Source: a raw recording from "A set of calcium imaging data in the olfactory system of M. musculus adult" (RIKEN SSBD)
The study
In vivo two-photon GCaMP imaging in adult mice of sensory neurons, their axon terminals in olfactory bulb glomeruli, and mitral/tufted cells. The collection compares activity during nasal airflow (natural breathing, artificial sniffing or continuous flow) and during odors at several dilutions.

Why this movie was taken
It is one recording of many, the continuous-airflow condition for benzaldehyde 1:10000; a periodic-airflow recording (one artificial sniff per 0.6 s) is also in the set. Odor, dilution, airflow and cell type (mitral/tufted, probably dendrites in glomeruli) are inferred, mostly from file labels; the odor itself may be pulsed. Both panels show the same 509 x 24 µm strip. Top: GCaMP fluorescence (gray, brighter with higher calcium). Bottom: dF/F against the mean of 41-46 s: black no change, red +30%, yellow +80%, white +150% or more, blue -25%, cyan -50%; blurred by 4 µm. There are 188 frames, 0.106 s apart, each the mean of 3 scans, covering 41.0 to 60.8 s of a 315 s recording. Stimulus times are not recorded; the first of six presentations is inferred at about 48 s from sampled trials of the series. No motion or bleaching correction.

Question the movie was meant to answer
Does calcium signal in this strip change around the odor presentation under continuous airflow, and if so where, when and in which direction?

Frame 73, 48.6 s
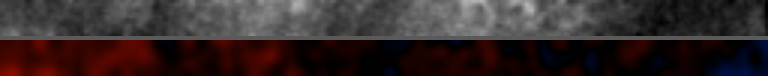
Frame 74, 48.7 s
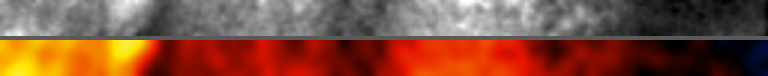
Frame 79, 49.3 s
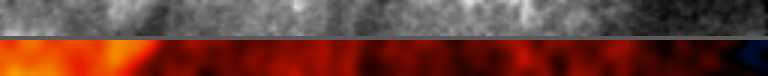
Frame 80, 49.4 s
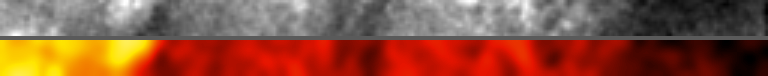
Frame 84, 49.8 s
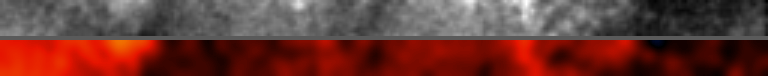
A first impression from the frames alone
The glomerulus that follows airflow least leads the odor response and outlasts the others. Seen: in both bursts the end domain is the first to approach its peak, and it is the slowest to clear, still raised at 50.1 s when the middle is below its mean. From the notes: in the companion recording airflow pulses swing the middle glomerulus by 10-20% but the end domain by only a few percent. Inference: airflow sensitivity and odor latency are separate properties of each glomerulus, perhaps through receptor affinity, receptor position in the nose, or inhibition set locally. The opposite ordering argues against airflow change as the cause of the response.

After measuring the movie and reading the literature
Weakly airflow-following glomerulus rises early to odor
In one strip of mouse olfactory bulb, the glomerulus that follows pulsed air least reaches half of its odor response about 10-80 milliseconds before its neighbors in two recordings, but it does not reliably outlast them, and the cause of the early rise was not tested.

Glomeruli are the units in which input from one odorant receptor type meets mitral and tufted cell dendrites; some also follow air movement without odor. The first reader noticed that the glomerulus at the left end, which follows air pulses least, seems to answer odor first and fade last, and inferred that airflow sensitivity and odor latency are separate properties.

The test that inference needs, many glomeruli over many presentations and dilutions, cannot be run here. The data are one strip, two movies, one presentation each.

The early rise is real. The left domain reaches half its peak first in 4 of 4 bursts, and leads other regions in 16 of 16 comparisons, 15 beyond 2 SD of noise. Under continuous air its lead over the middle glomerulus is 58 and 74 ms, under pulsed air 12 and 28 ms. The timing steps at the domain border, so scan order, motion or averaging of scans cannot order the domains this way. Whether onset itself is earlier is less certain: under continuous air the 20% lead over the middle falls to 9±17 ms with another baseline, so part of the effect may be a steeper rise, including from indicator saturation.

The late finish is mostly not supported. Under continuous air half-decay is unresolved and two of four regions are nominally later; the left outlasts only the middle glomerulus, which falls below a baseline raised by spontaneous events. Under pulsed air it is last at quarter-decay but not at half-decay. A shallow dip between bursts, striking under continuous air, does not repeat in the companion once the sniff rhythm is removed.

The airflow contrast is real: air pulses move the left by 0.02 dF/F and the middle by 0.145, against odor peaks of 1.2-1.3. This amplitude mismatch, more than response order, argues against airflow change as the cause of the bursts. It shows coexistence of weak airflow following with an early, strong odor response in one glomerulus, no more.

Glomerulus-specific odor drive is the likeliest cause, about even odds, but is untested; a toy lower-threshold model yields only about 15 ms. Receptor position and saturation remain open.

The kind of result is known. Glomerular latencies span about 150 ms, glutamate input to mitral/tufted dendrites varies in onset and duration, and sensory input timing has been reported as not explained by mechanosensory dynamics (PMC6768483). What remains is one further example in mitral/tufted dendrites. The probable source, Iwata et al. 2017, could not be read.

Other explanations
1. Indicator saturation, higher resting calcium or different indicator level in the left domain, steepening the rise without a latency difference. For: left flat at 0.80-0.81 in frames 75-76; 20% lead unresolved in the continuous movie while 50-80% leads are; toy model gives about 20-50 ms. Against: same domain reaches 1.19 in the companion, and there the 20% lead is clear. About 0.2.
2. Receptor neurons placed earlier on the airflow path. For: such sequences are published. Against: nothing measured here; untestable without receptor identity. About 0.15.
3. Local inhibition shortening the middle glomerulus and pushing it below baseline. For: middle -0.09 at 50.2-50.5 s. Against: middle resting signal fluctuates (SD 0.051) and events raised its 41-46 s baseline; half-decay does not differ; does not explain the left's lead over other regions. About 0.1.
4. Scan timing, motion, display scaling, 3-scan averaging or interpolation as the whole cause. For: leads are below the 106 ms frame. Against: step at the border, shifts at most 0.35 px, two readouts, and frame 74 differs without interpolation (75% against 32-44%). Under 0.03.
5. Airflow change causing the bursts. Against: left airflow signal 0.02, odor peak 0.8-1.2; the order of responses alone is weak evidence. A true airflow step was not tested. Under 0.05.

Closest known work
PMC6768483 (opened in passages), nearest: receptor-neuron input in dorsal and lateral bulb. Same: glomeruli differ in odor timing, not explained by clean-air (mechanosensory) dynamics nor, in the dorsal bulb, by amplitude. Different: sensory axons, inhalation, regional patterns. Left as new: only one example in neighboring mitral/tufted glomeruli, seen under continuous and pulsed air.
PMC6397951 (opened in passages): onset latency is glomerulus-specific across about 150 ms in juxtaglomerular cells; the lead here lies within that range. No airflow comparison in the passages read.
PMC8059884 (opened in passages): glutamate input onto mitral/tufted dendrites differs in onset and duration between glomeruli for one odor; calcium correlates with it.
PMC6597857 (opened in passages): mitral/tufted latency and duration diversity under artificial inhalation.
PMC13116878 (opened in part): cites airflow responses in about half of glomeruli in axons and 80% in mitral dendrites, varied in amplitude.
PMC7378796 (opened in passages): sniff locking varies among sensory neurons; cites Iwata 2017.

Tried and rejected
Gray-panel amplitudes: display black level inflates dF/F (left 3.2 against 0.8 in colour) and peaks clip; used only as a timing check. Colour decoding residual averages 1.7-2.6 of 255. Threshold choice: the lead holds at 50-80% but not securely at 20% in the continuous movie. Scan gradient, motion and baseline choice tested. Withdrawn from my first version: that the shallow dip and a third-sniff response single out the left; after rhythm subtraction they do not. Airflow-latency correlation not claimed: too few domains. Decay constants not used: baseline-dependent (left 0.20-0.22 s; middle 0.10 s or undefined).
Processing: each frame averages 3 scans, which blurs timing equally everywhere and cannot reorder domains; the 4 µm blur could mix signals only at borders; the excerpt hides five of six presentations.

